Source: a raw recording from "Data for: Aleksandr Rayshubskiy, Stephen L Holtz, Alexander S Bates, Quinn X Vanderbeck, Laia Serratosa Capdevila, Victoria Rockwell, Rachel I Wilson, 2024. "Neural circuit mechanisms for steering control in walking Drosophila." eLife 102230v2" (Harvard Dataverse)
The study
The paper concerns neural circuits for steering in walking Drosophila. This deposit holds 177 two-photon trials of the central complex from four experimental and four control flies. Controls are inferred to lack the P-EN1 driver.

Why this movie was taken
It is one of many routine trials, not chosen for its content, apparently made to test how puffs meant to activate P-EN1 neurons affect E-PG compass neurons. From labels only: GCaMP6f in E-PG (60D05), ATP-gated channel P2X2 in P-EN1. The living fly is inferred to be tethered on a ball; walking is not shown. Top: green, channel 1 (inferred GCaMP6f); magenta, red detector, source unknown. Bottom: green dF/F of the same field, black-red-yellow-white, 0 to 2.2, relative to each pixel's 20th percentile. 250 frames, 0.2421 s each, 0 to 60.5 s. Inferred puffs at 10.7, 23.4, 40.9, 51.6 and 59.2 s (about frames 45, 97, 169, 214, 245); substance (presumably ATP), dose and site unrecorded. Each frame averages 3 volumes of 16 planes, so depths overlap; smoothed, no motion correction, so brain movement can alter dF/F. Neuropil, orientation and scale are not given.

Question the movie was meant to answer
Does the level or position of the green signal change over the trial, and does any change relate to the puff times?

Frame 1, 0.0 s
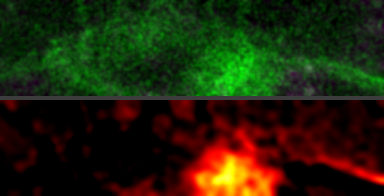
E-PG neurons are the fly's compass cells. In other work, their arbors tile the ellipsoid body in wedges and their axons reach the protocerebral bridge, and recurrent excitation with broad inhibition confines activity to a local "bump" that tracks heading. P-EN1 neurons carry heading and turning signals from the bridge back to the ellipsoid body, offset by about one wedge, so stronger P-EN1 drive on one side normally pushes the bump around as the fly turns. In this fly, P-EN1 cells are inferred to carry P2X2, a cation channel opened by ATP that flies lack natively, so a puff should depolarise them and show whether they can move or reshape E-PG activity.

The first puff is more than 10 s away, so the activity here is ongoing rather than evoked. E-PG calcium is concentrated in one patch, well above its own low baseline, while GCaMP6f is visible but mostly near baseline in the rest of the arbor. That fits a bump, probably holding one heading, although the neuropil is not identified and overlapping depths prevent assigning wedges or glomeruli. A thin process beyond the patch is also raised, but the dark strip along it suggests slight brain displacement could contribute.

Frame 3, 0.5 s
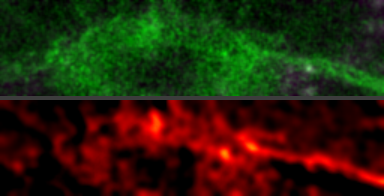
The E-PG population passes its concentrated activity up the arch without any puff. The patch in the lower limb drops by 0.2 s and is only slightly above baseline by 0.5 s, while the shoulder above it stays raised and calcium grows at the top. A fall this quick is compatible with firing there dropping sharply and GCaMP6f decaying over a few hundred milliseconds.

The order, lower limb, then shoulder, then top, suggests a bump being carried through neighbouring E-PG cells: as the heading signal shifts, newly driven cells recruit inhibition that silences the old ones. The new activity is broader and far weaker, though, so the bump has also weakened or flattened as it moved.

Sideways brain movement does not explain this step, because the arch holds the same position from 0.0 to 0.5 s; a change in depth remains possible, and the thin process beside its dark strip is still offset from its usual place. Spontaneous changes this large and fast set a high bar for calling a later shift puff-evoked.

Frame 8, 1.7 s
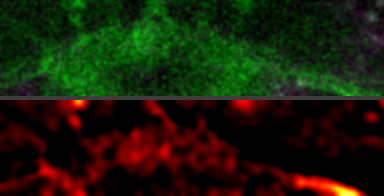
Calcium builds up in the E-PG arbor at the top of the arch, then appears to fall, again with no puff. The small focus seen at 0.5 s strengthens in place by 0.7 s and holds to 1.2 s, while raised calcium spreads into neighbouring arbor. This favours the handover idea: a new group of E-PG cells may have taken over as recurrent excitation sustained it, though without walking data the heading link is a guess.

The drop at 1.5 s is less trustworthy as neural silencing. Raw fluorescence dims across much of the arbor, and by 1.7 s the arch and thin process have shifted together, while new structures enter at the edge. The brain has therefore moved, probably partly in depth, perhaps as the fly strained or stepped. The process's dark strip has switched sides, so its apparent activation, now and in earlier frames, is probably largely displacement. A weak focus still remains within the shifted arch.

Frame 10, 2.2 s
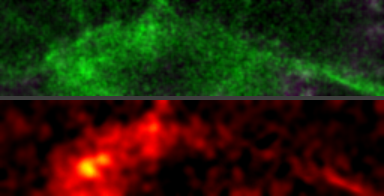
E-PG calcium climbs again and becomes concentrated on one side, still more than 8 s before the first puff. At 1.9 s the rise is broad, strongest at the top of the arch and weaker down both limbs. By 2.2 s one limb holds a strong peak, more than double its baseline, while the top stays moderately raised and the opposite limb falls back. This one-sided pattern fits a bump forming or extending along the arbor, with excitation supporting the active cells and broad inhibition probably quieting the rest. A shift in the fly's heading signal could drive this, but that is a guess.

Brain movement explains less of this step than the last. The arch is settling back and the thin process's apparent activation shrinks, yet the limb brightens locally in raw fluorescence too. Part of the 1.9 s recovery may be tissue returning to the imaged depths, which strengthens the case that the 1.5 s dip was largely displacement.

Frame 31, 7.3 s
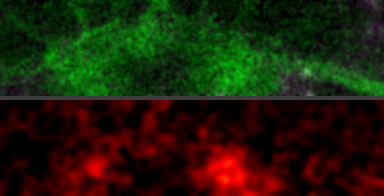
E-PG activity changes place repeatedly before any puff, like a bump being carried back and forth. The active group stays in the first limb at 2.9 s, shifts to the shoulder and top of the arch by 3.9 s, and is back in the limb at 4.9 and 5.6 s. The neighbouring positions suit recurrent excitation recruiting adjacent cells, with inhibition quieting the rest, and P-EN1 turning input could drive such shifts, though without walking data that is a guess.

By 7.3 s the opposite limb holds the main patch, while the first limb keeps only a small focus. Activity is not seen crossing the top, so the bump may have jumped, passed beyond the imaged edge, or moved between these moments.

The brain is displaced at 4.9 and 6.3 s, but the weakening before the switch is genuine: the first limb is still weak at 6.8 to 7.0 s, when the tissue is back in place. The old group therefore faded for about a second before the new one appeared, rather than being pushed out by it. Raw GCaMP6f agrees at 5.6 and 7.3 s, supporting a real relocation.

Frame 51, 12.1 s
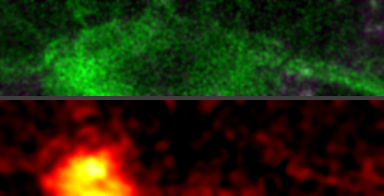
E-PG cells of the low arbor between the limbs switch on within about half a second of the first inferred puff at 10.7 s, and the activity then settles in the first limb. Beforehand, opposite-limb activity passes over its shoulder to the top by 8.3 s and fades, and E-PG calcium is low by 9.7 and 10.4 s, so the bump had weakened or left the imaged field (9.0 s is spoiled by displacement). By 10.9 s calcium appears along the low edge between the limbs, by 11.2 s it forms a bright low band, and by 11.4 s it leans into the lower first limb. By 12.1 s that limb holds a compact patch about three times baseline, while the opposite limb and top stay near baseline.

This timing fits ATP opening P2X2 in P-EN1 cells, which excite E-PG neurons [PMC5440168]; recurrent excitation would then sustain the patch and inhibition quiet the rest. The arch is displaced at 10.9 to 11.2 s but back by 11.7 s, and raw GCaMP6f brightens strongly, so the patch and its climb into the limb are real. Still, a startle or turn could also bring the bump here, so one puff does not establish cause.

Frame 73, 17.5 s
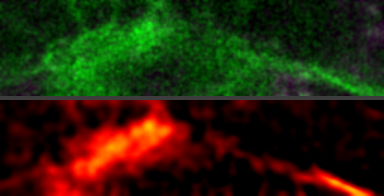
The E-PG network keeps the same group of cells active for about 5 s after the puff, then activity moves up the first limb with no new puff. The lower-limb patch peaks at 13.1 s, falls to roughly half that dF/F by 13.8 to 14.1 s, partly rebounds by 14.6 s, dips again at 14.8 to 15.3 s, recovers by 15.6 s and is still strong at 16.5 s, while the opposite limb stays near baseline. GCaMP6f decay alone cannot explain this persistence and repeated recovery. Recurrent excitation could hold the bump under fluctuating drive, though lingering ATP or a steady heading would also fit. Raw fluorescence in the silent opposite limb changes very little through the dips, so a depth shift can account for little of them.

By 17.5 s calcium stretches from the lower limb to the top, strongest near the top but weaker than before. The lower limb starts losing calcium by 17.3 s as the shoulder gains it, and raw GCaMP6f brightens locally, supporting a real shift to neighbouring cells, probably driven by the fly's own turning signals. The brain is slightly displaced at 17.5 s, which explains much of the thin process's streak.

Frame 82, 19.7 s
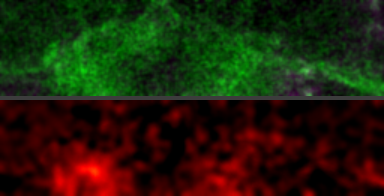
The E-PG network completes its excursion to the top of the arch, pulls its activity back into the lower first limb and then lets it go, with no puff nearby. At 17.7 s the arch is back in place and the peak sits at the top while the lower limb is weak, so the shift that began at 17.3 s was a true one. By 18.0 s the top has lost most of its calcium and the active group is again on the shoulder and limb, retracing its path through neighbouring cells. At 18.2 and 18.5 s the lower limb holds a compact peak at over 2.5 times baseline, which recurrent excitation with inhibition of neighbours could produce. A brief turn and its reversal could cause such a round trip, though that is a guess. After 19.2 s the peak falls, roughly halving by 19.7 s, as expected if these cells cut their firing and GCaMP6f decays.

As it fades, the low arbor and the opposite limb rise weakly, and raw fluorescence brightens there too, while the top stays quiet. This may be the start of a handover like that before 7.3 s, by the low route, but the signal is still faint.

Any puff effect did not fix the bump permanently.

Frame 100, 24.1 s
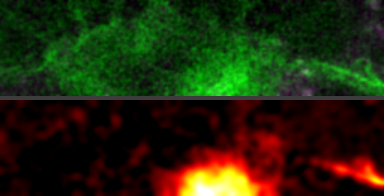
A different group of E-PG cells takes over abruptly just after the second inferred puff at 23.4 s. Beforehand, the first limb falls nearly to baseline by 20.4 s, then spontaneously reactivates by 21.4 s, with calcium reaching the top by 22.6 s and contracting into the lower limb by 23.3 s. At 23.6 s that patch is fading, and at 23.8 s a new one appears at the low edge between the limbs, toward the opposite limb. By 24.1 s the lower opposite limb exceeds three times baseline and the first limb is almost silent. Opposite raw GCaMP6f changes in the limbs, with the arch in place, support real relocation.

P-EN1 cells opened by ATP through P2X2 could excite the new E-PG group, whose recurrent excitation and recruited inhibition would shut down the old one. A startle-driven turn could do the same. The first puff also brought activity to the low arbor first, but it then settled in the other limb, so the final place may depend on where the bump started.

A curled neurite on the thin process brightens together with the low patch while the tissue is still, so it probably belongs to the active E-PG cells and fills with calcium as they fire.

The weak opposite-limb rise at 19.7 s was not a handover: it faded.

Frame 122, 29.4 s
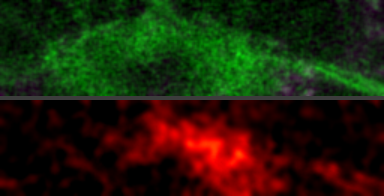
The E-PG network holds activity in the opposite limb for about 5 s after the second puff, then lets it weaken and spread toward the top. The active group climbs from the low arbor up the limb and peaks above three times baseline by 25.8 s, while the arch barely moves, so neighbouring cells were probably recruited. The first limb stays near baseline until about 27 s, as expected if inhibition still enforces one bump.

Calcium then drops sharply by 27.5 to 27.7 s, rebounds in the same place at 28.4 s, and by 29.4 s is weak and stretched from the limb toward the top. The rebound suggests renewed drive rather than simple GCaMP6f decay. A depth shift is a poor explanation for the dip, because the first limb and top brighten slightly as the opposite limb dims; easing of shared inhibition when the dominant group falters would fit better.

The first puff was followed by a similar sequence at similar delays, in the other limb. Lingering ATP acting through P-EN1, or recurrent excitation outlasting the puff, could produce this; two sparsely sampled repeats cannot exclude coincidence or behaviour.

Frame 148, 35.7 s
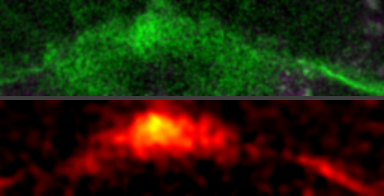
The E-PG network carries its activity from the opposite limb to the top of the arch with no puff nearby, advancing in back-and-forth steps. Calcium is weak and low in the opposite limb at 30.4 s, recovers there by 31.6 s, stretches over the shoulder to the top by 32.6 s, falls back at 33.5 s, then climbs again. By 35.7 s cells at the top peak at about 2.5 times baseline, the lower opposite limb is nearly silent, and a faint rise reaches into the first limb.

Raw GCaMP6f brightens at the top as it dims in the opposite limb, supporting real relocation. Recurrent excitation probably recruits neighbouring cells while inhibition quiets those left behind; small alternating turns, relayed by P-EN1, could produce the reversals, but that is a guess. The thin process sharpens by 35.7 s, so a depth shift may contribute.

The weakening at 29.4 s did not end the opposite-limb activity. Because dips and rebounds recur 7 to 10 s after the puff, the similar sequences after both puffs are weaker evidence of a puff effect.

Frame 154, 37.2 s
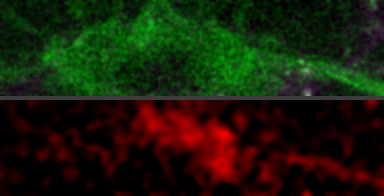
The E-PG network fails to carry its activity on into the first limb; instead activity weakens and falls back toward the opposite limb, almost 4 s before the third puff. Cells at the top decline gradually until 36.2 s, then drop by 36.4 s as the opposite shoulder rises. By 36.7 s that shoulder is the stronger part, at roughly twice baseline, while the faint first-limb rise has faded. Raw GCaMP6f dims at the top and brightens in the opposite limb, favouring a real reversal among neighbouring cells, probably driven by another turning signal.

Calcium then dips broadly at 36.9 s, and by 37.2 s only a weak band joins the top to the opposite limb. Such a broad, low bump suggests less drive to the ring, so that recurrent excitation no longer sharpens one group. The arch stays in place and the quiet parts of the arbor dim only slightly, so a depth shift could exaggerate the weakening but not produce it.

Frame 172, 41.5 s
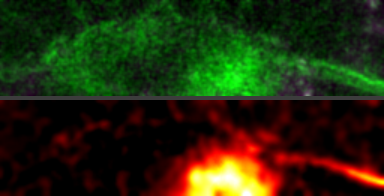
A strong, compact group of E-PG cells switches on in the low arbor and lower opposite limb within about 0.6 s of the third inferred puff at 40.9 s. Beforehand, that limb rebounds spontaneously in two pulses to about twice baseline, at 37.9 and 38.6 to 38.9 s, then activity spreads back to the top by 40.1 s and is weak and diffuse by 40.8 s (39.4 s is spoiled by displacement). At 41.5 s the limb exceeds three times baseline while the top falls quiet. Raw GCaMP6f brightens locally as the top dims and the arch shifts little, so the change is probably neural.

All three puffs have now been followed within about a second by activity at the low edge of the imaged arbor, which strengthens the case for P2X2-driven P-EN1 excitation recruiting E-PG cells there, with inhibition clearing the rest. A startle-driven turn remains possible. This time activity moves down the same side rather than swapping limbs, so a puff need not move it across; what repeats is the low starting place. The thin process brightens too, probably as an active E-PG neurite, though displacement is not fully excluded.

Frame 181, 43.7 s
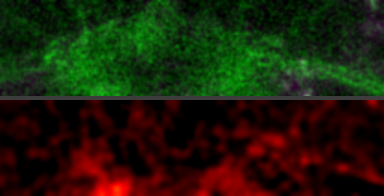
The E-PG network holds the post-puff patch in the lower opposite limb for only about 2 s, then drops it and begins to shift activity along the low arbor to the first limb. Calcium there peaks above three times baseline at 41.8 s and stays high through 42.8 s while edging up the limb, probably as neighbouring cells are recruited. It then falls by about a third by 43.0 s and is weak by 43.7 s, fast enough to suggest an abrupt loss of drive followed by GCaMP6f decay.

As it falls, the low arbor between the limbs becomes raised, most at 43.2 s, and the lower first limb rises too. By 43.7 s the centre of activity lies between the limbs and toward the first one, still below twice baseline. The top stays quiet and the arch holds its place, so the bump is probably being carried through the low part of a closed ring, partly beyond the imaged edge, rather than over the arch.

The first two puffs were followed by about 5 s of activity, so any P-EN1-driven hold has no fixed duration. The thin process fades alongside the patch, fitting shared neural activity.

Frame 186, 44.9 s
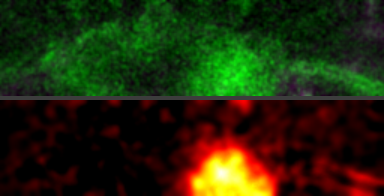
The E-PG network abandons its move into the first limb and returns activity abruptly to the opposite limb, about 3.5 s after the third puff and with no new one. First-limb calcium reaches roughly twice baseline at 44.0 s, then falls by 44.2 s, when both limbs are weak. By 44.5 s the lower opposite limb is at about 2.5 times baseline, and it exceeds three times by 44.9 s while the first limb goes quiet. Raw GCaMP6f brightens strongly there with the arch in place, so the switch is probably neural.

The top never lights up, while the low arbor between the limbs stays moderately raised throughout, so the bump probably returned by the low route it had taken. Competition, with renewed drive letting one group recruit itself and inhibit its rival, could also produce the swap. The 43.7 s loss was therefore an interruption, not the end of opposite-limb activity.

Lingering ATP acting through P-EN1 could restore the patch, but so could a turn. A peak this strong long after a puff makes post-puff strength less diagnostic.

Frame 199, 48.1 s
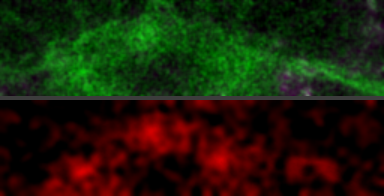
The E-PG network holds its restored bump in the opposite limb for about 3 s, then loses it abruptly with no puff nearby. The active group climbs from the lower limb at 44.9 s, exceeds three times baseline at 45.4 s and stretches over the shoulder by 45.9 s, probably as neighbouring cells are recruited. It weakens by 46.7 s and partly rebounds by 47.6 s in the same cells, which implies renewed drive unless depth changed.

By 48.1 s, calcium is weak and split among the opposite limb, top and first limb. Raw GCaMP6f dims in the opposite limb but brightens locally at the other two, so uniform dimming cannot explain the change. When the dominant group stops firing, the inhibition it recruited should ease, perhaps letting several groups compete before one wins; averaging over a fast move could look similar.

The thin process brightens and dims with the patch, and the arch does not shift between 47.4 and 48.1 s, so shared activity is the simpler reading there.

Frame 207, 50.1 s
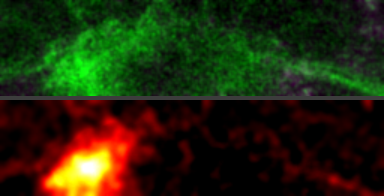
The E-PG network resolves its split activity in favour of one group, with no puff involved. By 48.4 s the three weak sites of 48.1 s have faded to a faint rise, mainly in the limb farther from the thin process. Calcium there exceeds twice baseline by 48.8 s while the top and other limb fall nearly silent. This strengthens the competition idea: recurrent excitation probably amplifies the leading group, which recruits inhibition that shuts down its rivals.

The brain shifts at 49.1 to 49.3 s, so the patch's apparent descent and the thin process's streak are largely displacement. With the tissue back in place, calcium rises from 49.8 s to more than three times baseline at 50.1 s and reaches toward the shoulder. Raw GCaMP6f brightens locally too, so extra drive, perhaps a turning signal, probably recruited neighbouring cells.

This spontaneous peak, 1.5 s before the fourth puff, matches the post-puff ones, so strength alone cannot identify a P2X2-driven response.

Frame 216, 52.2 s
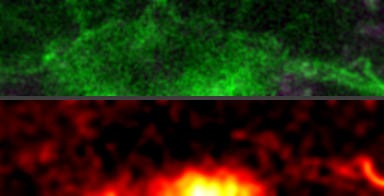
The E-PG network holds a strong bump until about the fourth inferred puff at 51.6 s, then moves it across the lower arbor within roughly 0.7 s. In the limb farther from the thin process, the active group contracts away from the shoulder by 50.5 s and stays above three times baseline through 51.5 s. By 52.0 s that patch has weakened and sunk, and a low band of calcium links it to a second site. By 52.2 s that site, between the limbs and toward the thin process, holds the peak while the old limb is near baseline. Opposite raw GCaMP6f changes, with the arch in place, support relocation.

This low route, bypassing the top, fits a closed ring and supports earlier guesses of passage beyond the lower edge. ATP acting through P-EN1 could recruit the new cells, whose inhibition silences the old; a startle-driven turn could too. All four puffs have now brought activity to this low arbor within about a second, whichever part of the ring was active before. The curled neurite on the thin process lights up again with the low patch, as after the second puff, so it probably belongs to the same E-PG cells.

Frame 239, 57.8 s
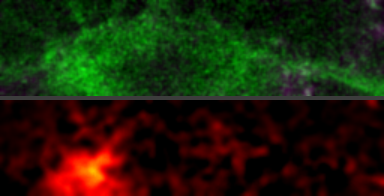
The E-PG network keeps its activity in the low arbor and the limb nearer the thin process for about 2.5 s after the fourth puff, then switches it back and forth between the limbs. Calcium there dips at 53.2 to 53.5 s and exceeds three times baseline at 54.2 s. By 54.9 s the far limb is active and the near one weak; this reverses by 55.9 s, and the lead then alternates again, far at 56.1 s, near at 56.6 s and far at 56.9 s. The far limb still leads at 57.8 s, at roughly twice baseline. Raw GCaMP6f changes oppositely in the limbs, supporting real relocation.

The top stays quiet while the low arbor between the limbs stays raised until about 57.3 s, and an intermediate band spans it at 54.7 s. The bump therefore probably swings through the low ring, sometimes faster than the frames resolve; two mutually inhibiting groups taking turns would also fit. Rapid turns, or P-EN1 drive outlasting the puff, could tip the balance. The patch has already climbed into the near limb by 53.9 s with the arch in place, so that climb is real, although the arch then shifts at 54.2 to 54.4 s.

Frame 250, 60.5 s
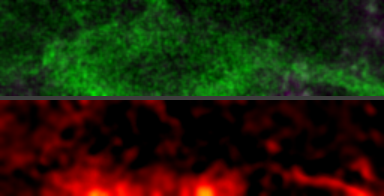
The E-PG network is already releasing its far-limb activity when the fifth inferred puff arrives at 59.2 s, then moves activity to the low arbor between the limbs. Calcium in the far limb surges above three times baseline at 58.3 s, but is falling by 58.8 s, so the puff did not start that decline. The low arbor and near limb rise by 59.5 s. At 60.0 s a low band joins the limbs, peaking toward the far one, and by 60.5 s two foci share it at about twice baseline. The arch holds its place through 59.8 s and moves only slightly afterwards, and the curled neurite on the thin process lights up again, so these are probably active E-PG cells.

ATP-driven P-EN1 excitation could recruit the new cells. The band could also be two competing groups or a fast move averaged together.

Unlike the earlier puffs, no strong compact patch settles in one limb before recording ends 1.3 s later. Yet the place and delay match: all five puffs bring calcium to the low arbor, peaking 0.7 to 1.0 s later, and no rise there away from the puffs is as large. Limb activity shifts spontaneously just as strongly, so it is this low-arbor step that is tied to the puff. Whether P-EN1 drive or a startle-driven turn causes it remains open.

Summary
E-PG compass neurons usually concentrate activity in one compact group. In other work, recurrent excitation and broad inhibition form this heading bump, and P-EN input shifts it [PMC5440168]; heading was not shown here. Calcium began in the limb near the thin process (0.0 s), then passed over the shoulder to the top and moved spontaneously among both limbs and the top. After the first puff (10.7 s), the low arbor between the limbs lit up (11.2 s), and activity settled in the far limb (12.1 s) for about 5 s, with dips. It made a brief trip to the top at 17.7 s. Just after the second (23.4 s), activity switched through the low arbor to the near limb, later reaching the top (35.7 s). After the third (40.9 s), diffuse activity condensed in the low arbor and near limb, faltered at 43.7 s and returned without a puff (44.9 s). Activity was split at 48.1 s, then reformed in the far limb by 50.1 s. After the fourth (51.6 s), it crossed the low arbor to the near limb and later alternated. After the fifth (59.2 s), two modest foci shared the low arbor (60.5 s). Brain movement distorted several moments.

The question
Largely answered for timing, not for cause. E-PG calcium clearly changes in level and position: opposite raw GCaMP6f changes between sites, with the arch in place, support real relocation at 24.1, 35.7 and 52.2 s. The change tied to the puffs is a specific one: after all five, calcium rises in the low arbor between the limbs, peaking 0.7 to 1.0 s later, wherever the bump was before. No rise there away from the puffs is as large, and randomly shifted puff times almost never reproduce it. All three puffs in another trial of this fly (trial 17) do the same, and a trial of this fly without puffs shows nothing comparable. Strong limb patches, by contrast, also arise spontaneously (44.9, 50.1 s). P2X2-driven P-EN1 excitation of E-PG cells fits. However, of two control flies, one showed no such response to six puffs but the other had a strong rise after one of ten, the fields differ, puff times are inferred, and a startle or turn was not excluded. Walking records and more controls are needed.

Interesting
1. Activity swaps limbs while the top stays quiet and the low arbor between them is raised (43.0–44.5, 52.0, 54.7–57.1 s). The bump probably crosses the low, partly unimaged ring; two competing groups remain possible. The swaps are fairly certain, the route is moderately so. Faster imaging of the whole ring, with heading, would settle it.

2. One dominant group sometimes gives way to weak, multi-site activity before another wins (48.1–50.1 s) or the same one returns (27.5–28.4 s). Shared inhibition may relax, letting groups compete. Confidence is moderate to low, since averaging could mimic coexistence. Single-volume imaging while silencing ring inhibition would test it.

3. Patches dip and rebound in the same cells (13.1–15.6, 27.0–28.4, 53.0–54.2 s). This could reflect pulsed drive, perhaps linked to walking or turning. In the first two, quiet parts of the arbor do not dim in step, so depth shifts are an unlikely full explanation; confidence is moderate. A calcium-insensitive marker in the same cells, with ball tracking, would test it.

4. A curled neurite on the thin process lights up with the low arbor (24.3, 52.2–53.0, 59.8 s), even when the tissue is still. It probably belongs to the E-PG cells recruited there. Labelling single E-PG cells would show this.

